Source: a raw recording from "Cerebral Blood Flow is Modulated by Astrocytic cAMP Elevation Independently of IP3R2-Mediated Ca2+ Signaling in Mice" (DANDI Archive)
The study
The authors ask whether a rise in cAMP in mouse cortical astrocytes, which wrap the brain's blood vessels, changes vessel diameter, and whether that needs calcium release through the IP3 receptor type 2. bPAC, a bacterial enzyme that makes cAMP under blue light, was expressed in astrocytes by AAV.

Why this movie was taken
It is one of several recordings following astrocyte cAMP and calcium together in bPAC mice given blue light; it was not chosen for what it shows. Female C57BL/6j mouse, 11 weeks, somatosensory cortex, two-photon, one field in two channels. Left: Pink Flamindo, brighter when astrocyte cAMP rises. Right: GCaMP, brighter when astrocyte calcium rises. Whether the mouse was awake is not stated for this file. The clock counts stored frames (0 to 149), not true seconds; interval and scale are unknown. Both channels go dark at 36 to 38, probably detector shielding during the blue pulse, whose time is not stored. Frames 1-150 of 193, spatially smoothed, fixed contrast per channel; motion and bleaching uncorrected. Flickering grain and fine ripples are detector noise.

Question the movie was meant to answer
Do the astrocyte cAMP and calcium signals change after blue light, and if so where, when and in which direction?

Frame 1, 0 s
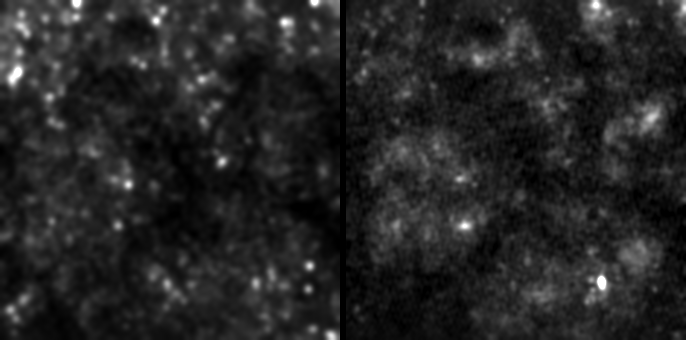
These cortical astrocytes are at their pre-light baseline: cAMP looks low, and calcium is uneven between territories with no wave to judge from one frame. Each astrocyte fills its own territory with fine, bushy processes and sends endfeet onto nearby vessels. Its calcium signals come largely from stores released through IP3 receptor type 2, while its cAMP normally rises when Gs-coupled receptors, such as those for noradrenaline, drive adenylyl cyclase. Here bPAC bypasses the receptors, so blue light should make cAMP inside the astrocytes directly, testing whether calcium then follows.

GCaMP fills cloud-like patches, probably the bushy arbors of several astrocytes, with a few much brighter small spots that may be local calcium microdomains or simply dense label. The darker gaps between them are probably neuronal cell bodies, vessels or poorly labelled tissue, but no vessel is marked, so endfeet cannot be assigned with confidence.

Pink Flamindo gives a dim, diffuse signal, consistent with low resting cAMP, studded with bright puncta. These are probably clumped sensor or autofluorescent granules rather than points of high cAMP. Brightness in either channel also depends on expression, so only change over time within the same cells can report signalling.

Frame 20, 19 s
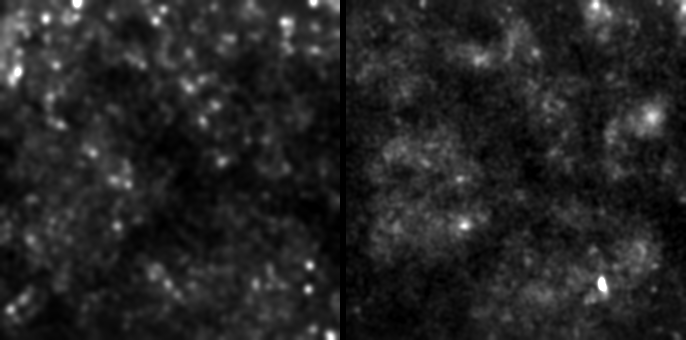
The astrocytes stay at rest, with neither cAMP nor calcium moving in a sustained direction over these first 20 or so stored frames. Pink Flamindo keeps the same dim, diffuse level across the territories, so there is no sign of bPAC already making cAMP under the imaging laser, although a low, steady dark activity would not show up as a change.

The Pink Flamindo puncta hold their places and only flicker, which favours clumped sensor or autofluorescent granules, probably lysosomal, over local cAMP signals. The brightest GCaMP spots also persist throughout. Spontaneous microdomain calcium events in astrocytes usually come and go, so dense label or a steadily calcium-rich compartment now looks likelier than the microdomain activity suggested earlier. The arbors around them show no spreading wave of the kind that store release through IP3 receptor type 2 can produce. This quiet stretch gives a usable baseline for both signals.

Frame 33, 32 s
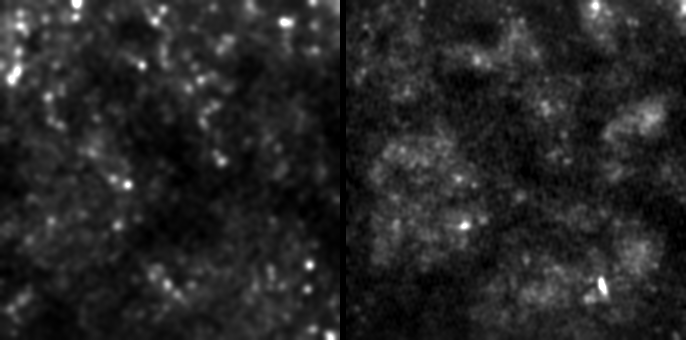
The astrocytes stay at rest until about 31 s, when a weak calcium rise begins in the left territory. GCaMP across its upper and lower arbor climbs to about 13% above the earlier level by 32 s, several times the baseline scatter, while the edge spot hardly changes. The lower right arbor gains a similar amount. Weak, patchy activity of this kind is common in resting astrocytes and probably reflects scattered store release, but it means calcium is not perfectly quiet just before the expected blue pulse.

The compact bright patch on the right looks more drawn out in the latest frame without becoming brighter overall, so it could be a slight shift in focus and is not evidence of a calcium event.

Pink Flamindo stays dim and diffuse across the territories. Its most changeable puncta brighten, fade and brighten again without moving, as expected of a few noisy pixels over fixed granules, not of cAMP building up and spreading through a cell. With resting cAMP this steady, bPAC is probably not being driven progressively by the imaging laser. This recording contains no light-only control.

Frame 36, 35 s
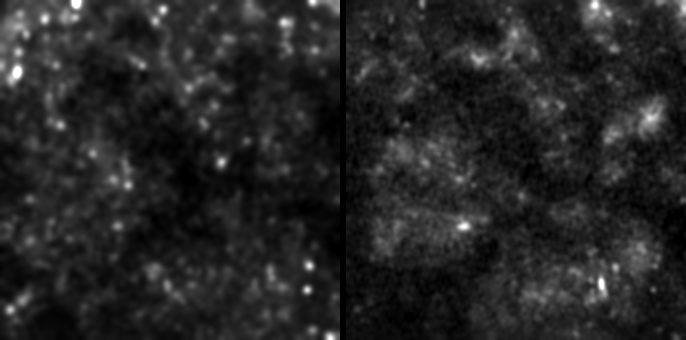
The left astrocyte raises its calcium modestly before any blue light is expected, then returns close to rest in the last frame before the dark gap. GCaMP in its upper arbor reaches about a quarter above baseline at 34 s, strongest at the outer side of the upper arbor and at the lower outer corner, and the lower right arbor gains about 15%. By 35 s the upper left arbor is back within a few percent of its resting level. The bright edge spot stays put and no front spreads from it, so this looks like scattered store release in fine processes rather than a wave.

This is a spontaneous event as far as the movie can tell, because both detectors are still open and nothing yet marks the pulse. It shows that these cells can become active without the light, which weakens any argument from timing alone.

Pink Flamindo stays low across the territories. It is about 9% higher in the upper left arbor for the single frame at 34 s, too brief for cAMP accumulation. The elongated spot in the lower right arbor dims in both signals at 35 s, as a small focus shift would do.

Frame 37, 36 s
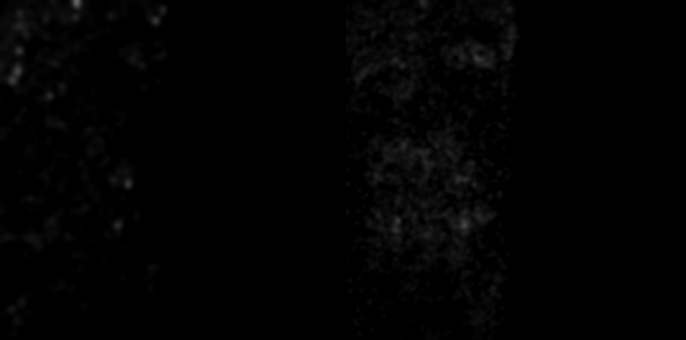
The astrocytes cannot be read during this interval, and the near-total loss of signal is not a fall in cAMP or calcium. Pink Flamindo and GCaMP vanish together along the same straight edge, which cuts through territories regardless of cell borders. This is how a detector gated off partway through a scan would look, and no cell process would stop there. In the faint half that remains, the familiar puncta and the left-hand arbor with its edge spot keep their places, so the tissue has not visibly moved.

If this gap is the blue pulse, bPAC is probably now switching on through its flavin-binding light sensor and converting ATP to cAMP, but any early rise is hidden. Pink Flamindo is built on mApple, and some mApple-based sensors brighten under blue light without their ligand. In cultured cells, however, blue light alone raised Pink Flamindo little, whereas with bPAC the rise was rapid (PMC5544736). An early jump could therefore be real cAMP, and it would be most convincing if it outlasted any change in calcium.

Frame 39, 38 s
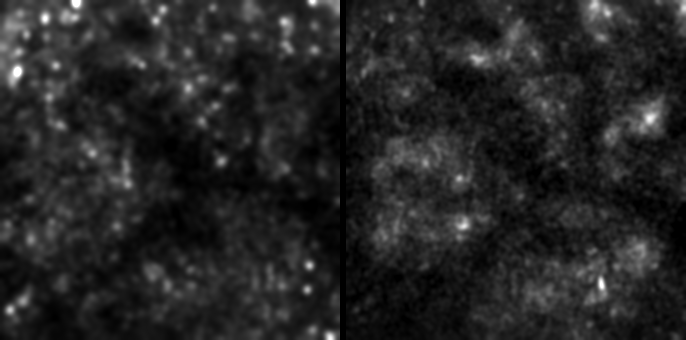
The astrocytes are readable again, with no obvious cell-wide jump in cAMP or calcium right after the gap. Both sensors return across the whole field at once, so the recovery reflects the detector reopening, not a response spreading through cells. Pink Flamindo is still dim and diffuse around its fixed puncta, only about 2% above its earlier level over the field, which argues against a large, lasting light artefact of its mApple core, though a brief one could have faded in the dark.

GCaMP shows the familiar left-hand arbor with its edge spot and the compact patch beside a dimmer process, without a wave. The left arbor is close to its resting level. The elongated spot in the lower right arbor, bright since the start, is about a fifth dimmer and thinner than before the gap. It had already begun to dim at 35 s, so a slight focus shift is likelier than a calcium change.

If the blue pulse fell in this gap, bPAC is probably still active, since its lit state takes seconds to decay in the dark. cAMP would then build up against breakdown by phosphodiesterases, and any calcium response through PKA or Epac could lag further behind.

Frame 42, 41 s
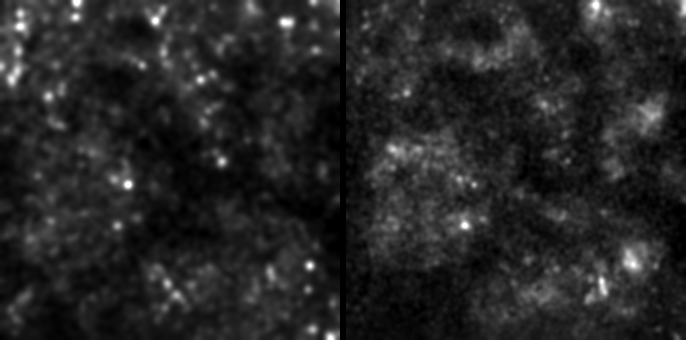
The astrocytes begin a weak calcium rise in at least two territories, with no lasting rise in cAMP. The GCaMP patch at the edge of the lower right arbor climbs step by step from 38 s to about 40% above baseline at 41 s and becomes more compact. Over the same frames the upper left arbor rises from about 11% to 28%, with a few of its processes standing out. The compact patch higher on the right does not follow. Local store release through IP3 receptor type 2 at separate sites would fit, with no front linking them.

The left territory showed a rise of similar size at 34 s, before the gap, so this one is not yet outside what these cells do without light.

Pink Flamindo is at most a few percent above baseline and its diffuse signal does not build up. At 41 s several upper left puncta change brightness relative to their neighbours without moving sideways, so the tissue is probably starting to shift in depth. That could sharpen fine processes and exaggerate the calcium change at this frame.

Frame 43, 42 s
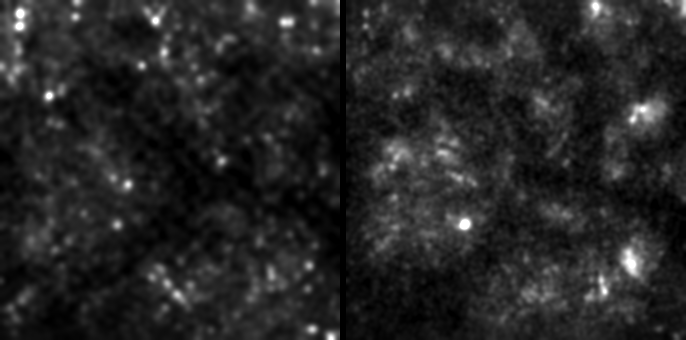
The astrocytes' calcium rise is growing at several separate sites, just as the tissue shifts briefly in depth. The GCaMP patch at the edge of the lower right arbor is about two-thirds above baseline and elongated. The upper left arbor is up about 40% and the lower part about 20%, and the compact patch on the right and a dim area between the arbors gain about a third. Separate hot spots releasing stored calcium through IP3 receptor type 2 would fit, since the tissue between them stays much dimmer.

Pink Flamindo puncta in the upper left change sharply in relative brightness, some doubling while others fade, yet none moves sideways. Diffuse Pink Flamindo falls in the left territory and rises in the lower right. Granules and cells entering and leaving focus explain this better than opposite cAMP changes in neighbouring cells. The bright edge spot also jumps in this frame, so part of its gain may be focus.

A sudden depth shift can come from the animal moving. If so, arousal and noradrenaline acting on Gq-coupled receptors could drive the calcium as well as bPAC could, although no behaviour was recorded.

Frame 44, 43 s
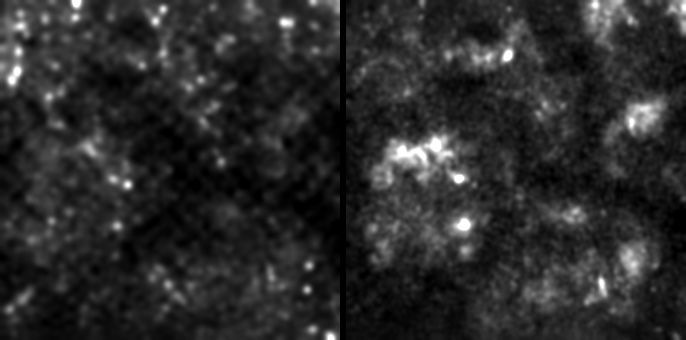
The astrocytes launch a strong calcium burst in several territories within one stored frame. GCaMP in the upper left arbor reaches about two and a half times its baseline along a connected, branching set of processes, and the lower arbor is up by half. The edge spot, its smaller neighbour and their surroundings brighten too. A dim area between the arbors doubles, and the compact patch on the right, the process near the top and the upper right corner gain 40 to 65%. The lower right patch, which rose first, has passed its peak but is still nearly half above baseline. Staggered starts at separate sites suggest several initiation points rather than one travelling wave, although a fast wave could be missed between frames.

Rapid store release through IP3 receptor type 2, amplified by calcium itself, is the likely source, but the frames cannot identify it. The upper left Pink Flamindo puncta have regained their usual pattern, so the depth shift at 42 s does not explain this rise.

Pink Flamindo also brightens by about a quarter in the upper left arbor, with a pattern resembling GCaMP's. Appearing in the same frame as calcium, it may be GCaMP light leaking into this channel. bPAC may have triggered the burst, but a spontaneous or arousal-driven event remains possible.

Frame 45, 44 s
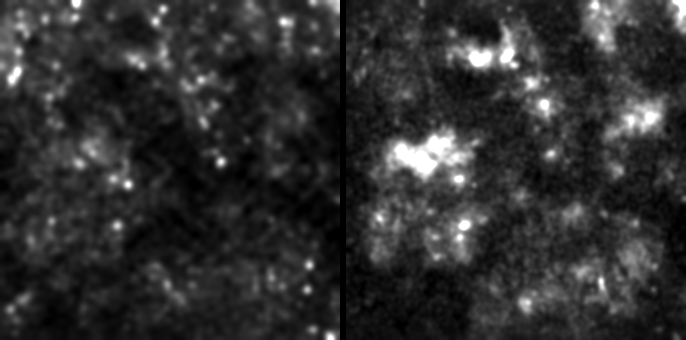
The astrocytes' calcium burst peaks, reaching nearly half the field, so it is not one-frame flicker. GCaMP in the upper left arbor stands at more than three times baseline and fills the gaps between branches until they merge, as expected if calcium-sensitised IP3 receptors recruit their neighbours, though display clipping hides the true peak. The lower left arbor is up by about 80% and the compact patch on the right has doubled. The lower right arbor gains nearly half with new hot spots, but the patch at its edge keeps fading.

Near the top, the process beside the persistent spot brightens sharply, the upper right corner more than doubles, and a string of separate spots lights up along the border of the dark central region, one frame behind the left arbor. That order fits several hot spots under a shared drive. The border could be a vessel wall lined by endfeet, but this is a guess.

Pink Flamindo rises with them, by about a third in the upper left arbor and half in the compact patch. Its map closely follows calcium's and the two gains keep a fixed ratio from site to site, which points to GCaMP bleed-through rather than cAMP. A small real cAMP rise beneath it cannot be excluded.

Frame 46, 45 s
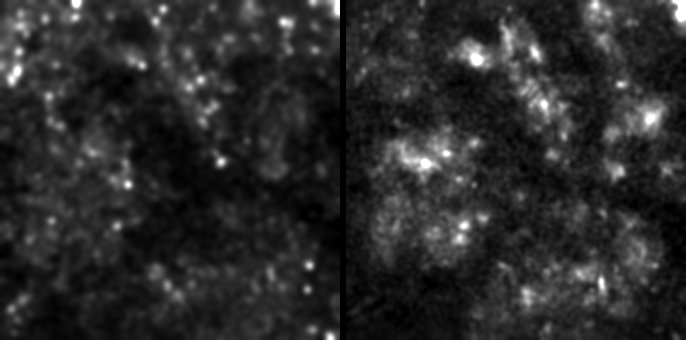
The left astrocyte territory is already clearing much of its calcium, while activity holds along the border of the dark central region and in the upper right corner. GCaMP in the upper left arbor falls from more than three times baseline to less than twice within one stored frame, leaving a dimmer branch and two hot spots. The border stays close to its peak, its separate spots becoming linked by fainter, patchy signal. SERCA pumps refilling the stores and plasma membrane pumps probably drive the fall as IP3 receptors close, so the border and corner are simply later in the same sequence.

The edge spot and the compact patch on the right fall with the left arbor, so they took part in the burst. Near the top, the brightest process shrinks, and a few small spots below the compact patch brighten. These staggered times fit local events better than one synchronous rise.

Pink Flamindo in the left arbor falls by about half in the same frame as calcium, while it stays raised along the border and in the corner, where calcium does too. Real cAMP would be expected to outlast calcium in the territory that fired first, so bleed-through is again the simpler reading.

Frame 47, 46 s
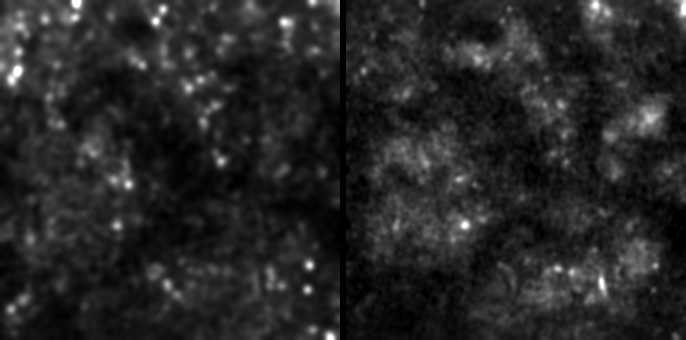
The astrocytes now clear calcium across nearly all the sites that were active, ending most of this burst within about three stored frames of its strong onset. GCaMP in the upper left arbor collapses to a diffuse haze about 12% above baseline, the brightest process near the top fades sharply, and the linked spots along the central border break into weak remnants. The compact patch on the right also drops, from about half above baseline to a tenth. The upper left puncta keep their usual pattern, so focus loss does not explain the fall. IP3 receptors are probably closing while SERCA and plasma membrane pumps remove calcium.

The lower right arbor, which joined late, still keeps about half of its modest rise, with two small bright points beside the elongated spot. The upper right corner also holds a remnant.

Pink Flamindo falls in the same frame to only a few percent above baseline in the sites that fired, following calcium down without a lag. The burst has thus passed without detectable cAMP accumulation, leaving its link to bPAC unproven.

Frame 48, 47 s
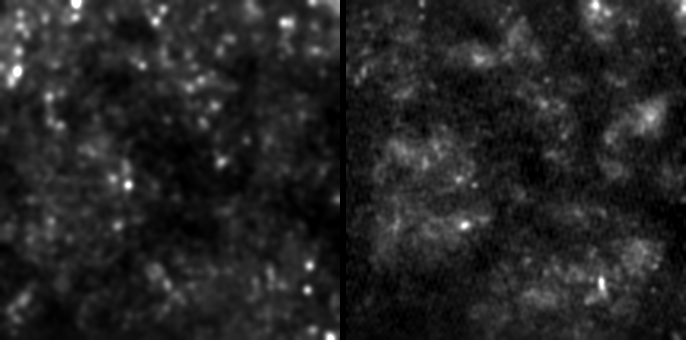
The astrocytes are settling after the calcium burst, with most of the fall already over. In the upper left arbor GCaMP keeps the diffuse, uneven haze it had at 46 s, about a tenth above baseline, while the central border is back to its resting level. The steep drop at 45 to 46 s has therefore given way to a slow tail, as expected when pumps bring calcium close to its resting level and the gradient of signal left to clear is small. GCaMP's own unbinding may also contribute to this tail.

The small bright points in the lower right arbor are gone, and that arbor is within a few percent of rest, so they were the last of its part in the burst. The compact patch on the right is also back at baseline with its dimmer process, having risen and fallen with the left arbor. Only the elongated spot shows no rise at all, which favours dense label there.

Pink Flamindo in the sites that fired is back at its earlier level around flickering puncta. The brief gain that accompanied the burst has left no territory-wide cAMP rise behind.

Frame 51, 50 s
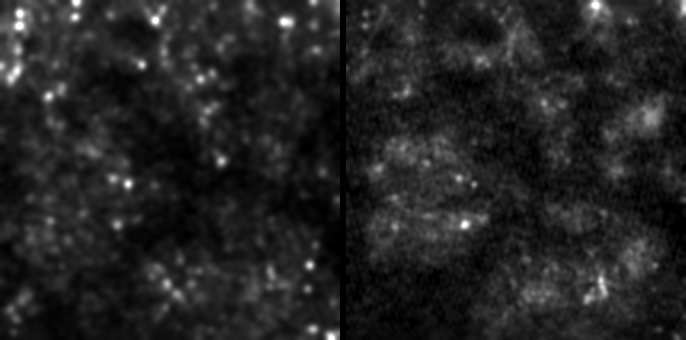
The astrocytes have returned to near rest after the calcium burst, with no second burst and still no detectable cAMP rise. GCaMP in the upper left arbor loses only a little more of its haze from 47 to 50 s, and the remnants along the central border stay weak. Calcium is therefore probably close to balance between leak and pump removal. IP3 receptors and stores may need time to recover before firing again, though a lack of further drive would look the same.

The compact patch on the right holds to 49 s, then dims and loses its link to the neighbouring process, while the elongated spot in the lower right arbor gains a side branch. Some Pink Flamindo puncta fade and others sharpen in that same frame, so a small focus shift explains these changes better than new calcium signalling.

Pink Flamindo's diffuse signal does not build up in any territory. If blue light came in the dark gap, bPAC's cAMP is still too small, too slow or too quickly broken down for this sensor to show, or expression here is weak.

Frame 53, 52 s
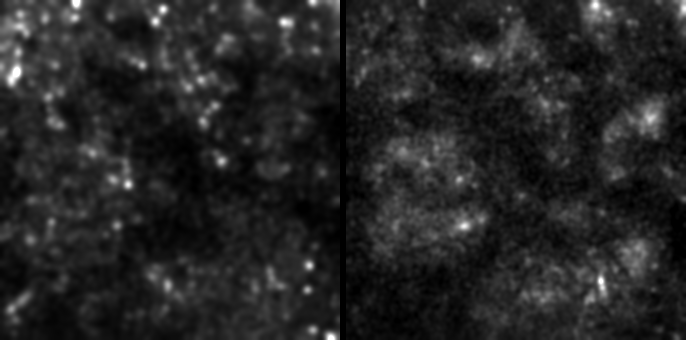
The astrocytes stay near rest, and what changes here is tissue settling back after the brief depth shift at 50 s rather than signalling. In the upper left of the Pink Flamindo field, a pair of puncta that had flared at 50 s fades to its usual brightness while the pair just below brightens again, so that by 52 s the pattern resembles the one before the shift. Such neighbour-by-neighbour exchange fits fixed granules leaving and re-entering focus, whereas cAMP diffuses and would lift the territory around them. The same exchange occurred at 42 s, so these are probably brief movements of the animal or brain, though breathing or a change in vessel calibre could also shift the tissue.

GCaMP agrees: the compact patch on the right regains its link to the curved process beside it, and the elongated spot loses the side branch it gained at 50 s. The left arbor is slightly fuller, by about 9% in its upper part, which could be a weak residual calcium signal but is far below the burst. Diffuse Pink Flamindo shows no clear gain, so cAMP accumulation remains undetected.

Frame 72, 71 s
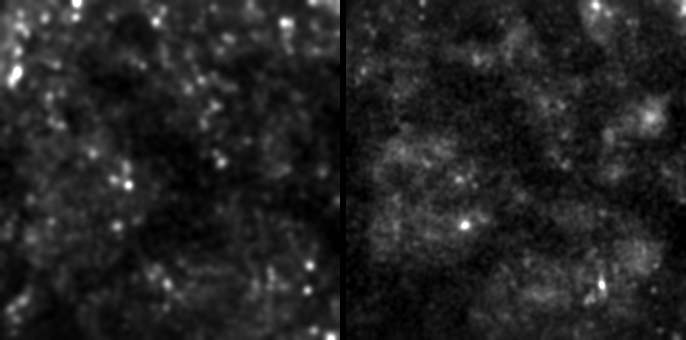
The astrocytes stay near rest, with no second calcium burst and no cAMP build-up more than 30 stored frames after the gap. GCaMP in the left arbor remains a few percent above baseline until about 65 s and is back at its resting level by 71 s, a slow end to the earlier activity, while the edge spot stays bright. Pink Flamindo remains dim and diffuse in every territory, and its upper left puncta keep their layout.

From about 68 s the process near the top left of the central region dims by roughly a fifth. Pink Flamindo around it falls in the same frames, and the dimming passes inward from the upper left as a broad patch that ignores cell borders. Something above the tissue casting a shadow, or a local shift in depth, would lower both sensors together, so this should not be read as falling calcium or cAMP. Bleaching would not travel across the field.

If the blue pulse was delivered, the sustained cAMP rise expected from bPAC is still missing. Phosphodiesterases may be matching its output, or expression may be weak.

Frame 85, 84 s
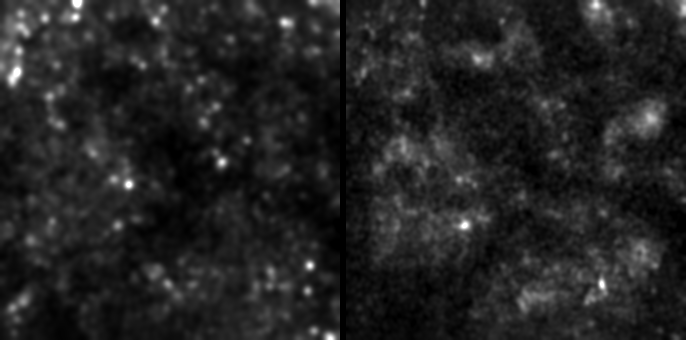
The astrocytes stay near rest throughout, and the main change is optical rather than cellular. The broad dimming that reached the process near the top at 71 s moves on across the upper part of the field, so that by 82 to 84 s the upper end of the central border and the cells near the upper right have lost about a fifth of their signal. GCaMP and Pink Flamindo fall by similar fractions over the same area, at a border unrelated to any territory. Calcium and cAMP need not change together in every cell they cover, so a shadow from above or a local depth shift is much the likelier cause. The process near the top partly recovers as the dim patch moves past it, which is not a new calcium rise.

Away from this patch, GCaMP in the left arbor stays within a few percent of its resting level. At 84 s a branched part of it and a short curved segment of the lower right arbor stand out a little more, but their overall gain is no larger than frame-to-frame variation.

Pink Flamindo outside the shaded area shows no lasting gain, so a delayed bPAC effect is still not detectable.

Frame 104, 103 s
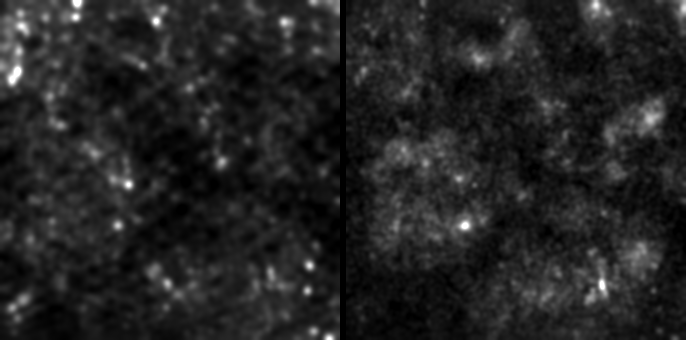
The astrocytes stay near rest over these 19 stored frames, with no second calcium burst. GCaMP in the upper left arbor varies by only a few percent around its resting level without filling in as it did at 43 to 44 s, and the lower right arbor and the left edge spot are equally steady. Stores have probably had time to refill, so the quiet more likely reflects too little IP3 drive to reopen the receptors.

The process near the top and the cells near the upper right remain dimmer than before 68 s, in both sensors alike. The broad dim patch responsible has now stopped moving. It lies over the upper part of the field and hides any small signal there, so only the left and lower territories can be judged.

In those territories Pink Flamindo stays within a few percent of its level before the gap, and its puncta and the short strand beside one of them keep their layout. With 65 stored frames gone since the gap, bPAC may already have relaxed to its dark state, making a delayed cAMP rise less likely, although the unknown frame interval prevents certainty.

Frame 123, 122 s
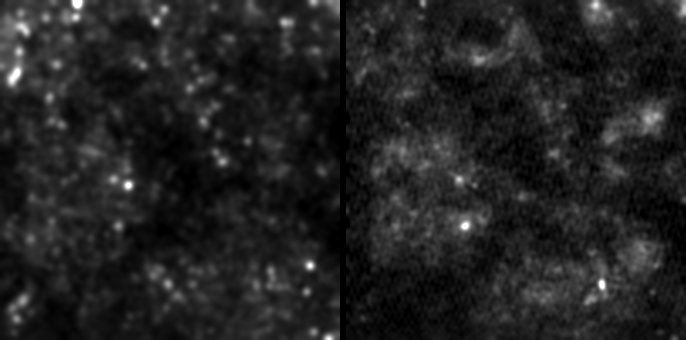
The astrocytes stay near rest, with neither a second calcium burst nor a detectable cAMP rise over these 19 stored frames. GCaMP in the left arbor keeps its uneven haze and persistent edge spot, and nothing fills in or spreads as it did at 43 to 44 s. The elongated spot in the lower right arbor is fuller from about 104 to 110 s and smaller again by 116 s, while its arbor does not follow. Pink Flamindo brightens at the same place over the same frames, so the spot probably moved slightly into focus rather than released calcium.

The process near the top still curves around the dark, rounded space it has bordered since the start, which could be a neuronal cell body or a vessel. Both sensors remain dimmed together over this part of the field.

Pink Flamindo's puncta keep their layout elsewhere, and the strand beside one of them only shortens and fades. The strong calcium burst therefore remains a single, transient event soon after the gap. Without repeats or a light-only control, that timing alone cannot tie it to bPAC.

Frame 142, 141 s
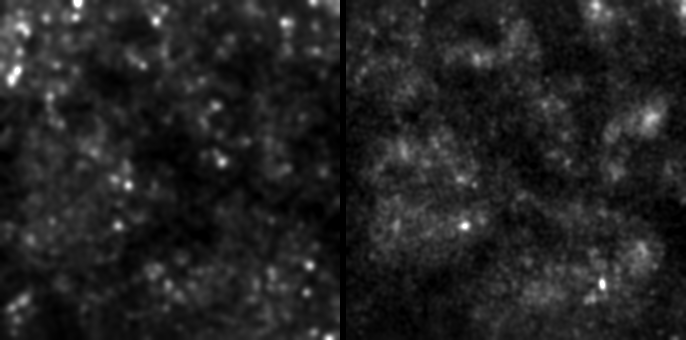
The astrocytes stay near rest, with no second calcium burst and no lasting cAMP rise roughly 100 stored frames after the gap. The most informative Pink Flamindo signal is a faint, diffuse patch in the upper left arbor, the territory that fired at 43 s. It is probably soluble sensor in a thicker part of the cell, so it should report cAMP better than the fixed puncta. It looks slightly fuller at 125 to 128 s, fainter at 132 to 138 s and partly recovered by 141 s, without net gain, so this is flicker rather than accumulation.

GCaMP in the same arbor looks clumpier by 141 s, but nothing fills in as in the burst, and the edge spot persists. The curved process near the top stays recognisable through 138 s and softens at 141 s, so the dark space it borders is probably a fixed structure moving slightly in focus. If bPAC was activated, its cAMP has probably been cleared by now or never reached the sensor's detection range.

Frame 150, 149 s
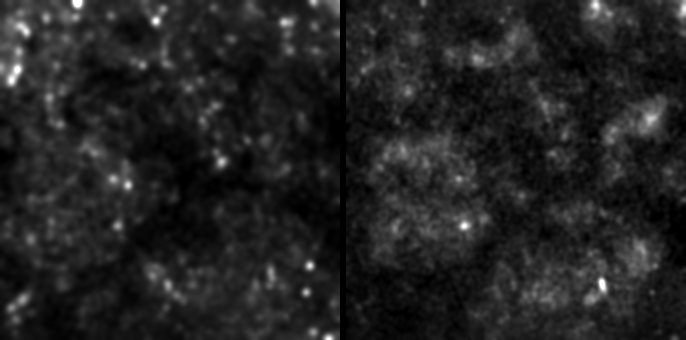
The astrocytes stay near rest to the end of this clip, with no second calcium burst and no cAMP build-up. The Pink Flamindo patch in the upper left arbor is a rounded halo at 142 s, then a narrower, slanted strand from 145 s on, while nearby puncta keep their layout. That looks like a thin process moving slightly through focus, so the patch is a poorer cAMP reporter than I suggested at 141 s.

In the same arbor, GCaMP outlines a dimmer centre more clearly by 149 s, perhaps a cell body that excludes the sensor. The edge spot persists, and the process beside the compact patch on the right sharpens without any spread.

The one strong response in the clip is the brief calcium burst at 43 to 45 s, in the left arbor, along the central border, near the top and on the right. It followed the dark gap, but a weaker rise preceded the gap, and one trial cannot tie the burst to bPAC. Pink Flamindo rose only with calcium, in the same places and frames, which looks like bleed-through. No lasting cAMP rise was detected, which does not mean that none was made.

